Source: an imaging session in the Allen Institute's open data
# A thin sheet of fast-motion neurons in a visual cortex that gratings suppress and set ringing

In this mouse, a high-contrast pattern sweeping quickly across the screen turned down two-thirds of the neurons in one column of primary visual cortex. At 253 µm below the surface, nine neurons in ten lost activity. Only 41 µm higher lay a sheet of cells in which one neuron in five did the opposite, responding more strongly the faster the pattern moved.

When the mouse sat still, the patterns also tended to set the whole column of tissue pulsing four or five times a second. The stimulus set the pace of this rhythm, and running all but abolished it. When it was strong, deep neurons gave only half the response they gave without it. Through all of this, the cells kept their preferred directions of motion.

## The circuit and the experiment

Primary visual cortex (V1) receives signals from the eye through the thalamus, mainly in layer 4, and passes them to layers 2/3 and 5. Its neurons prefer particular orientations and directions of motion, and local inhibitory cells limit how many respond at once.

The animal was a female mouse nearly eight months old. Excitatory and inhibitory neurons alike carried the fast calcium indicator jGCaMP8s, tethered to ribosomes to keep it in the cell body. The two classes cannot be told apart here, though most cortical neurons are excitatory. A two-photon microscope followed 3,406 neurons for an hour, in eight stacked planes 400 µm wide and 52 to 333 µm deep, at 10.7 images per second each. Activity is given as ΔF/F, the percentage change in a cell's fluorescence.

The mouse had no task. It watched drifting stripes (gratings) of one width, 0.04 cycles per degree, moving in eight directions, each shown for 2 s with 1 s of grey between. Some blocks varied contrast from 5% to 80% at a drift rate of 1 Hz. Others varied drift rate from 1 to 15 Hz at 80% contrast. There were 1,094 gratings, 26 blank trials and a six-minute grey pause halfway. The mouse was still on 84% of trials and ran on 8%. The logged stimulus times lagged the neurons' responses by one second, and all times below are corrected for that.

Cell bodies were small and crowded from 126 to 253 µm (10.6 to 10.9 µm across), then larger and sparser at 292 and 333 µm (12.4 to 12.8 µm). The step looks like the border between layers 4 and 5, but it is unusually shallow for those layers. I therefore name depths and treat layer identity as a guess.

## Strong, fast gratings suppress most neurons

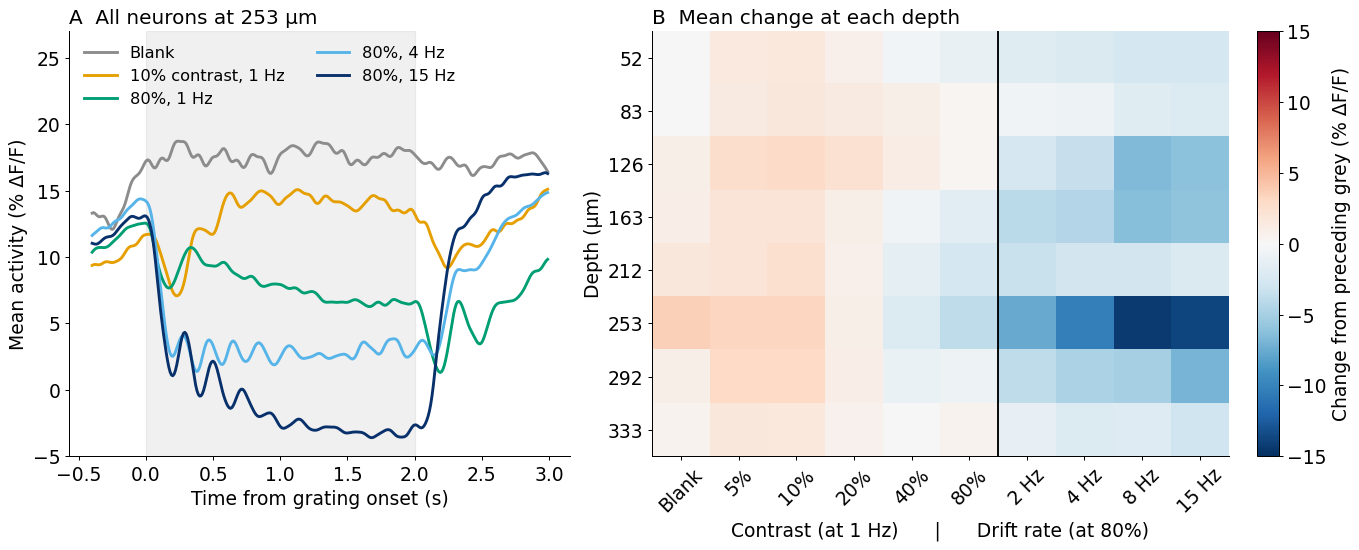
Faint gratings changed average activity little more than a blank trial did. Stronger and faster ones lowered it. Averaged over directions, the share of neurons significantly suppressed grew from 3% at the lowest contrast to 23% at 40% contrast. At the highest contrast it reached 42% at 2 Hz and 59% at 8 Hz. Taking 8 and 15 Hz together as "fast" gratings, 67% of all neurons fell below their level in the preceding grey and 14% rose above it.

Suppression was deepest at 253 µm. There 92% of neurons were suppressed, mean activity dropped by about 14% ΔF/F, and the population fell on 98% of fast trials. The drop was half complete in about 120 ms and half undone 200 ms after the grating ended. That is too quick for shadowing by dilating blood vessels. Nor was it borrowed from the surrounding tissue: 96% of these cells were suppressed with no background subtracted, and 84% with all of it subtracted.

Part of the effect reflects how active the cortex was in the short gaps between gratings. Compared with stillness during the long grey pause, 78% of neurons at 253 µm were still suppressed. Across all depths, however, the figure was 45%, and near the surface more cells were above that resting level than below it. Suppressed cells were also not simply unresponsive to gratings, since 39% of them were excited by some direction of slower motion.

Many of these neurons must therefore be active in front of a blank screen. The likeliest mechanism is that a large, fast grating recruits broad inhibition while exciting only a minority of cells enough to overcome it. A fall in thalamic input would look the same in this recording.

## Cells that prefer fast motion cluster in a thin sheet

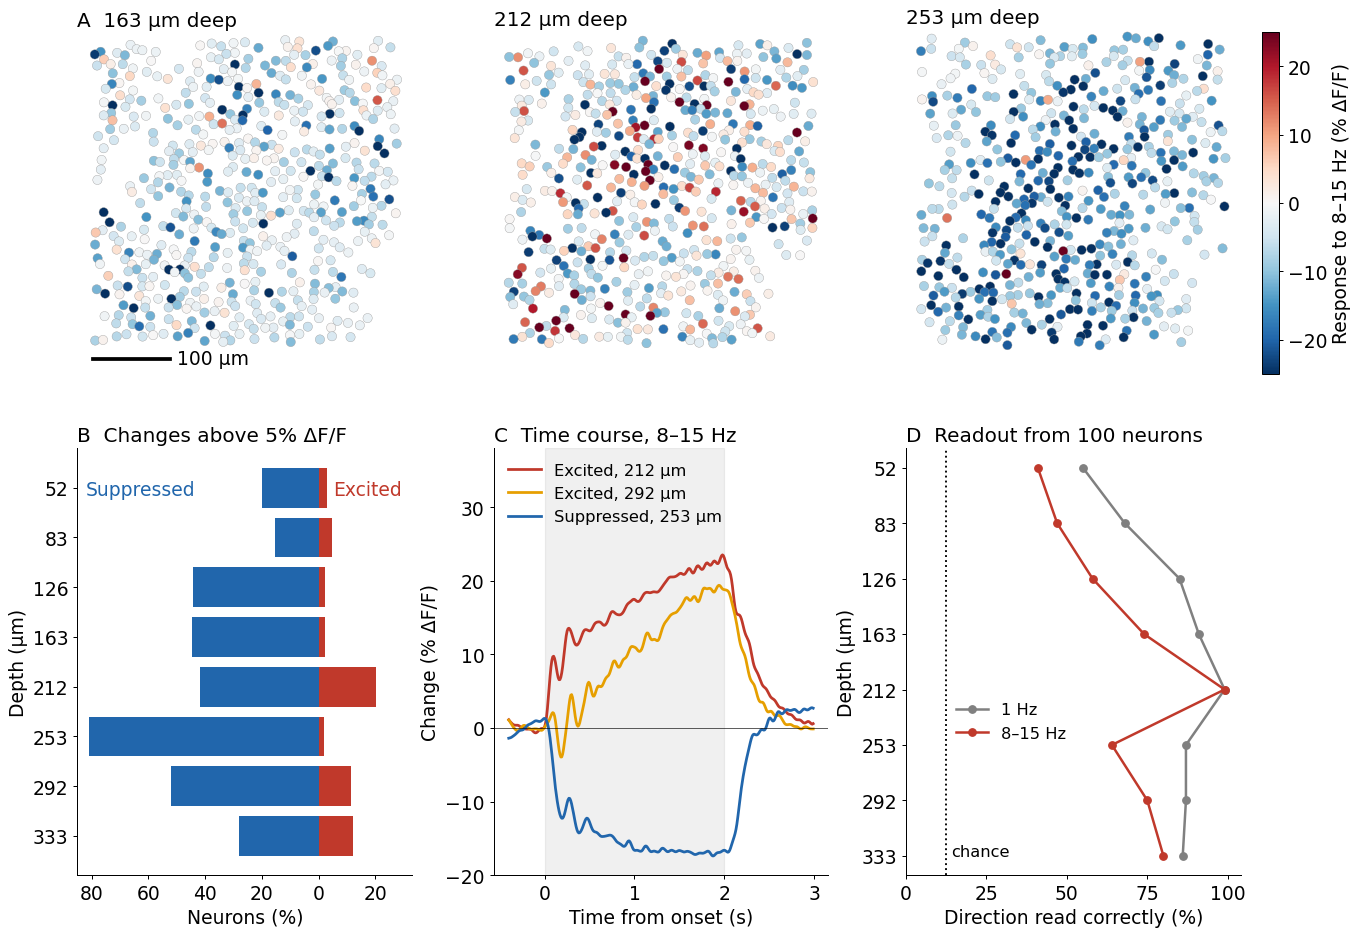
At 212 µm, 112 of 558 neurons (20%) were excited by fast gratings by more than 5% ΔF/F, averaged over all directions. In the plane above, only 12 of 546 were, and in the plane below only 9 of 521, about 2% each. The sheet is thus less than 90 µm thick. It spanned the field, making up 17% to 22% of the cells in every quadrant, and its members were mingled with suppressed neighbours.

These cells favoured high drift rates. Those identified in the first half of the session responded in the second half with 2%, 5%, 10%, 15% and 18% ΔF/F to drift rates of 1, 2, 4, 8 and 15 Hz. Their average response was still growing at the fastest rate shown. With only one stripe width, a preference for speed cannot be told from one for rapid flicker. Nearly all (99%) were tuned, mainly to the orientation of the stripes, and about half responded at least twice as strongly to one direction as to its opposite. From 100 neurons at this depth, the direction of a fast grating could be read correctly on 99% of held-out trials, against 74% for the plane above and 64% for the plane below. This plane was also the most informative about slow gratings, by a smaller margin.

Optics do not explain the sheet. Among equally bright cells, the shares in the three planes were 4%, 20% and 2%. Excited cells were as common whether or not they lay beneath a cell in the plane imaged at the same instant, which argues against light leaking between planes.

The sheet had no monopoly on fast motion. At least one direction of a fast grating excited 43% of neurons at 212 µm, but also 16% in the plane above, 5% in the plane below and about 30% in the two deepest planes. Two-thirds of all such cells lay outside the sheet's plane, and the other seven planes together still gave the direction on over 99% of trials.

The sheet's cells rose about 40 ms after grating onset, some 20 to 40 ms before the cells beneath them began to fall. Excited cells at every depth from 163 to 333 µm responded about as early to their best direction. At 292 and 333 µm, 11% to 12% of neurons formed a second group excited on average over directions, but these responded about equally to all drift rates. After a small early response to a fast grating they dipped below baseline at about 200 ms, then climbed for the rest of the two seconds.

My guess is that thalamic axons carrying fast signals end most densely in a narrow band, perhaps at the top of layer 4, and also recruit the inhibition that suppresses the cells just below. Responsiveness is known to increase from layer 2 to layer 4 (O'Herron et al., 2020, eNeuro), but my brief search found no description of a reversal this abrupt. One column in one mouse cannot show that it is general.

## Gratings start a rhythm and set its pace

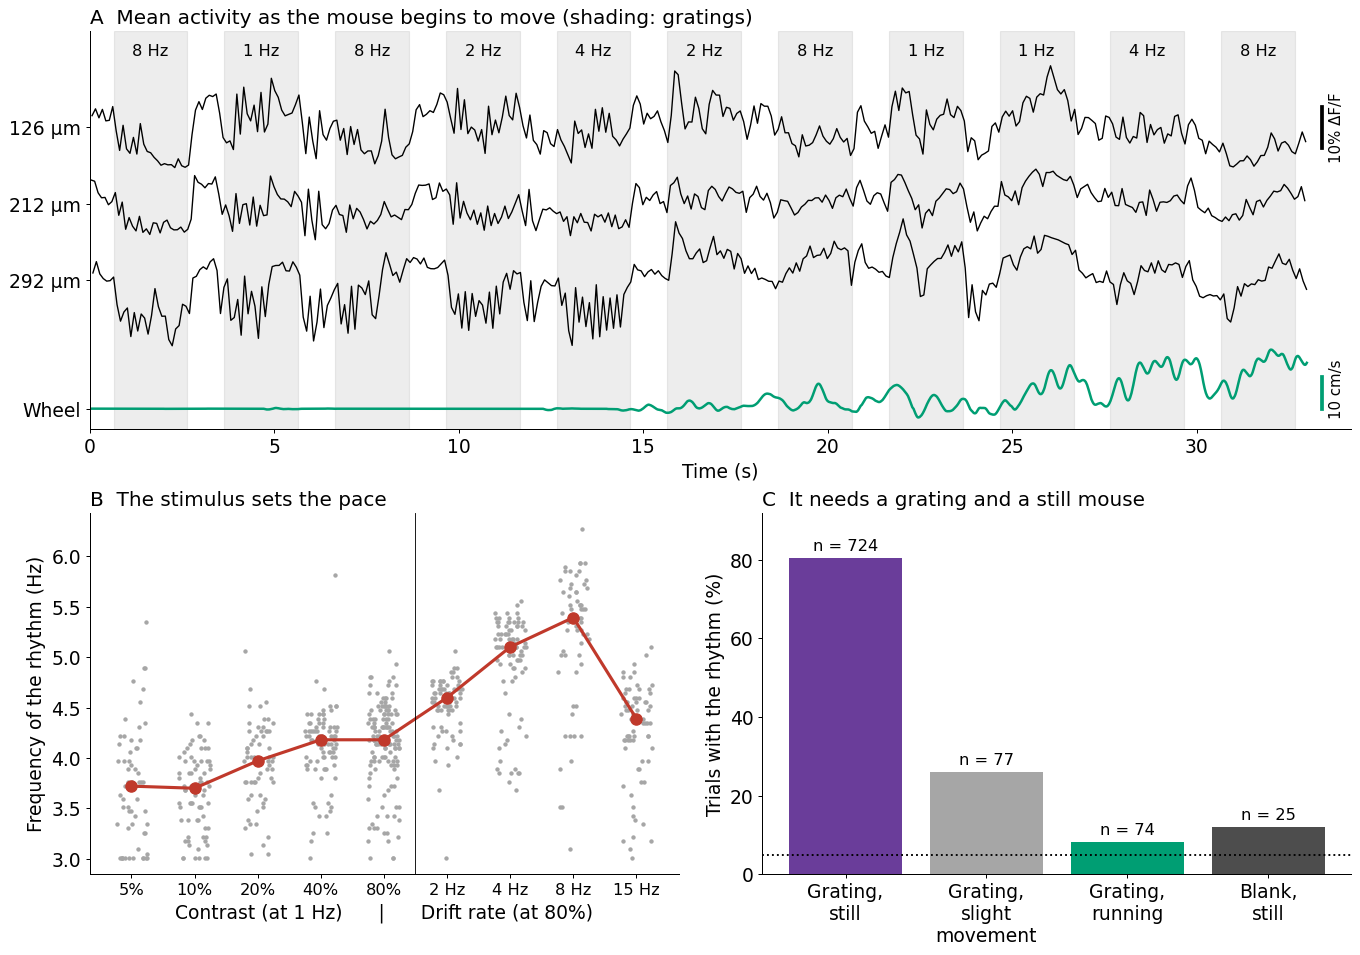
In the still mouse, the population often pulsed visibly on single trials. I count a trial as rhythmic when its oscillation exceeded that in 95% of still stretches of the long grey pause. By that standard, 80% of 724 still trials with contrast of 20% or more were rhythmic, compared with 12% of still blank trials. Even 5% contrast was enough on 63% of trials. Slight movement of the wheel cut the rate to 26%, and running cut it to 8% (6 of 74 trials). The rhythm came back quickly, appearing on all 15 still trials that followed running by less than five seconds.

The column pulsed as a unit. From 83 to 333 µm, every plane kept within about 10 ms of the plane at 292 µm, where the rhythm was largest. Essentially no cell moved in the opposite phase. Movement of the brain is an unlikely cause, because it should brighten some cells while dimming others, and the rhythm was just as common when the wheel was perfectly motionless.

Its frequency depended on the stimulus. With 1 Hz gratings, the median rose from 3.7 Hz at low contrast to 4.2 Hz at high contrast. It climbed to 4.6, 5.1 and 5.4 Hz for drift rates of 2, 4 and 8 Hz, then fell back to 4.4 Hz for 15 Hz drift. Each value repeated to within 0.3 Hz in the two halves of the session. The cortex was not merely following the stripes, since a 4 Hz grating produced a 5.1 Hz rhythm. The planes were sampled in a staggered order, which rules out a faster signal masquerading as a slow one. Orientation mattered too: the rhythm was nearly twice as large for one cardinal axis of motion as for the diagonals.

A 3 to 6 Hz rhythm resembling human alpha is known in mouse V1. It can be evoked by visual stimuli and consists of repeated hyperpolarisations of both excitatory and inhibitory cells (Einstein et al., 2017, Journal of Neuroscience). It has been tied to the loop between thalamus and cortex (Nestvogel and McCormick, 2022, Neuron). Senzai and colleagues (2019, Neuron) found that visual stimulation blocked an ongoing bout and that stimulus offset often triggered one. Here it ran through the stimulus on most still trials.

This is probably the same oscillator. Stronger thalamic drive could shorten each silent phase and so speed the cycle, with 15 Hz being a weaker drive than 8 Hz. That explanation is untested. Familiar stimuli are also known to evoke 5 Hz oscillations (Gao et al., 2021, Journal of Neuroscience), but this mouse's earlier viewing history is unknown, and the rhythm did not become more common over the hour.

## Deep neurons lose half their response during the rhythm

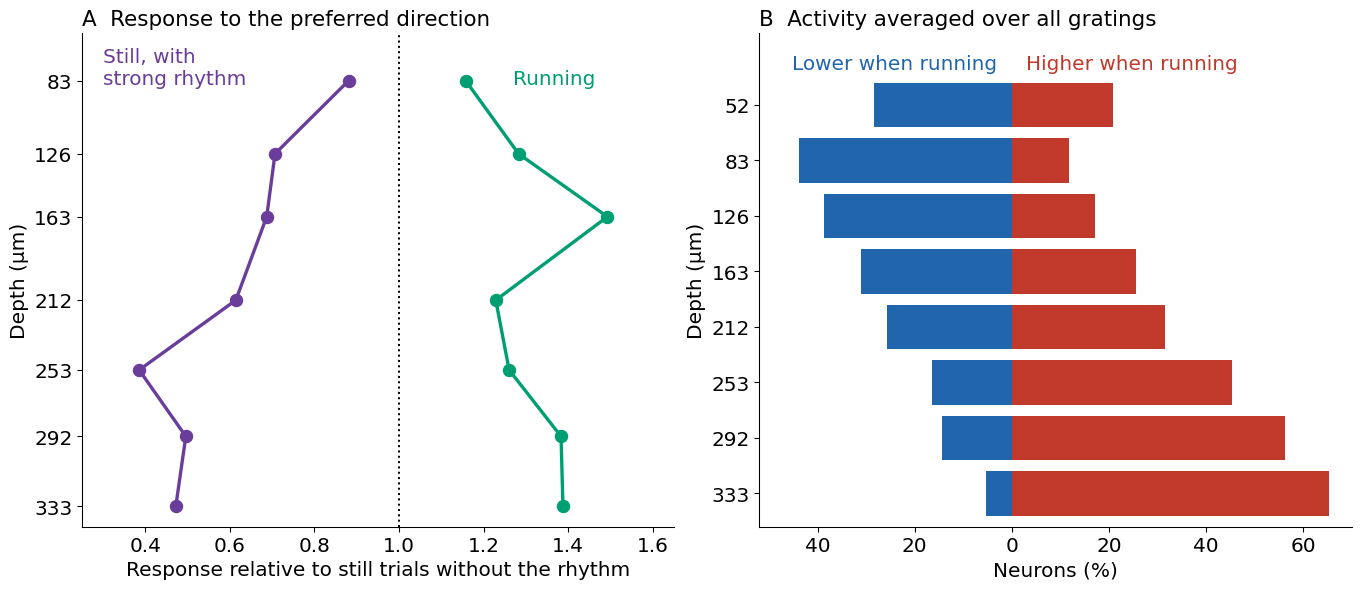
Half of all neurons (1,693) were excited by, and tuned to the direction of, gratings drifting at 1 to 4 Hz. In the still mouse, their response to the preferred direction averaged 23.6% ΔF/F on trials without the rhythm. For identical stimuli on strongly rhythmic trials it was 14.0%, a loss of 41%.

The loss grew with depth. It was 12% at 83 µm, about 30% at 126 and 163 µm, and 50% to 61% from 253 µm down. The two groups of cells excited by fast gratings differed in the same way. The sheet at 212 µm lost 28% of its response to those gratings on rhythmic trials, while the deep group lost 62%.

Two things were largely spared. The direction of the grating could still be read from the whole population on all 358 strongly rhythmic trials with contrast of 20% or more. Even with only 100 neurons, accuracy at 1 to 4 Hz slipped just from 98% to 96%. And suppression at 253 µm by fast gratings was the same with and without the rhythm, about 15% ΔF/F in each case. The rhythm therefore does not account for that suppression.

Einstein and colleagues also found weaker visual responses during this rhythm. The simplest reading is that each cycle imposes a shared pause, which removes spikes while leaving the pattern across cells intact. Deep cells may lose most because they are most tightly bound to the thalamic loop. The evidence is a correlation, however. No pupil measurements were available, and a dip in arousal could both permit the rhythm and weaken responses.

## Running favours deep neurons

Running nearly doubled the tuned neurons' response to their preferred direction, from 16.4% to 31.5% ΔF/F above the preceding grey for matched stimuli. The grey itself was quieter during running, so the level they reached rose less, by 1.5-fold. Gains of this size are familiar in mouse V1. But compared with still trials that lacked the rhythm, the response grew only 1.3-fold, with no clear trend over depth. About half of the benefit of running in this mouse thus went with the absence of the rhythm.

Individual cells differed, and depth predicted how. In the two deepest planes, 61% of neurons were more active during gratings when the mouse ran, and 10% were less active. In the upper four planes, 19% were more active and 37% less, and the average changed by under 1% ΔF/F. Each cell's change was consistent between early and late running bouts (correlation across cells 0.85).

Running also lowered activity in the grey gaps in 53% of neurons and raised it in about 10%. Mostly for that reason, strong gratings at 1 to 4 Hz, which lowered mean activity by 2.9% ΔF/F in the still mouse, raised it by 2.7% in the running mouse. Net suppression by slower gratings was a feature of stillness. Fast gratings suppressed the cells at 253 µm in both states, though by only about 8% ΔF/F during running.

These results rest on 87 trials from about 14 bouts, mostly in the second half of the session. The decreases are the less certain part, because the background also dimmed slightly during running on grey. Depending on how background and slow fading were removed, as few as a fifth of upper cells decreased, no more than increased, while the deep increases largely remained. A plausible mechanism is that arousal moves the thalamus from bursting to steady firing, which most helps the deep cells that the rhythm had most interrupted.

## The previous grating shapes the gap, but hardly the next response

Slow and fast gratings left opposite aftermaths. When a strong 1 Hz grating ended, the population dipped sharply and went on ringing through the grey on 74% of still trials, slowing from 4.2 to about 3.5 Hz. After a fast grating, ringing occurred on only 19% of trials, and the suppressed cells rebounded.

Just before the next grating, activity at 253 µm was therefore 5.9% ΔF/F higher after a fast grating than after a slow one. It was 7.0% higher after the faintest contrast than after the strongest. The new stimulus quickly erased most of these differences, which shrank to 1% to 2% ΔF/F between 0.2 and 0.7 s after onset.

Tuned cells showed no clear adaptation to a repeated orientation. On 81 such trials they began 2% ΔF/F higher, probably from lingering calcium or firing, and then added the same response as usual. The difference was 0.0 ± 1.6% ΔF/F on a response of 16%, so a change of about a tenth could have been missed. The main trace of the previous trial seems to be whether the network is still ringing, and new input overrides it.

## Preferences hold steady, and a fifth of tuned cells prefer faint gratings

Of 1,337 neurons clearly tuned in the first half of the session, 74% preferred exactly the same direction in the second half and 87% the same axis of motion. Two sets of trials interleaved in time agreed only slightly better, at 78% and 90%. Most apparent change was therefore trial-to-trial noise. A readout of the whole population, built on one half of the session and applied to the other, named the correct direction for 1,092 of 1,094 gratings, where chance is one in eight.

That included 107 of 109 gratings at 5% contrast, a stimulus that barely moved average activity. Among tuned neurons, 22% responded significantly more to 5% or 10% contrast than to 80%, and another 22% did the reverse. Cells that preferred 5% contrast in the first half gave 30% ΔF/F to it in the second half, against 9% to the strongest grating.

Millman and colleagues (2020, eLife) described such cells and linked them to a balance between two inhibitory types: VIP cells, which favour low contrast, and somatostatin cells, which favour high contrast. They found low-contrast preference mainly in layer 2/3. Here it occurred at every depth and was commonest at 253 µm, where suppression was strongest. There 31% of tuned cells preferred faint gratings and only 9% strong ones. Inhibition that grows with contrast could explain both observations.

The rhythm, which was larger at high contrast, probably contributes. On still trials without it, tuned neurons gave 18% ΔF/F to the two faintest contrasts and 22% to the two strongest. With it they gave 15% and 14%. Cells that preferred 5% contrast still favoured faint gratings when the rhythm was absent.

In this column, then, which direction a neuron prefers was close to fixed. How strongly it responded depended on its depth to within a few tens of micrometres, on the drift rate and contrast of the pattern, and on whether the cortex was ringing at that moment.

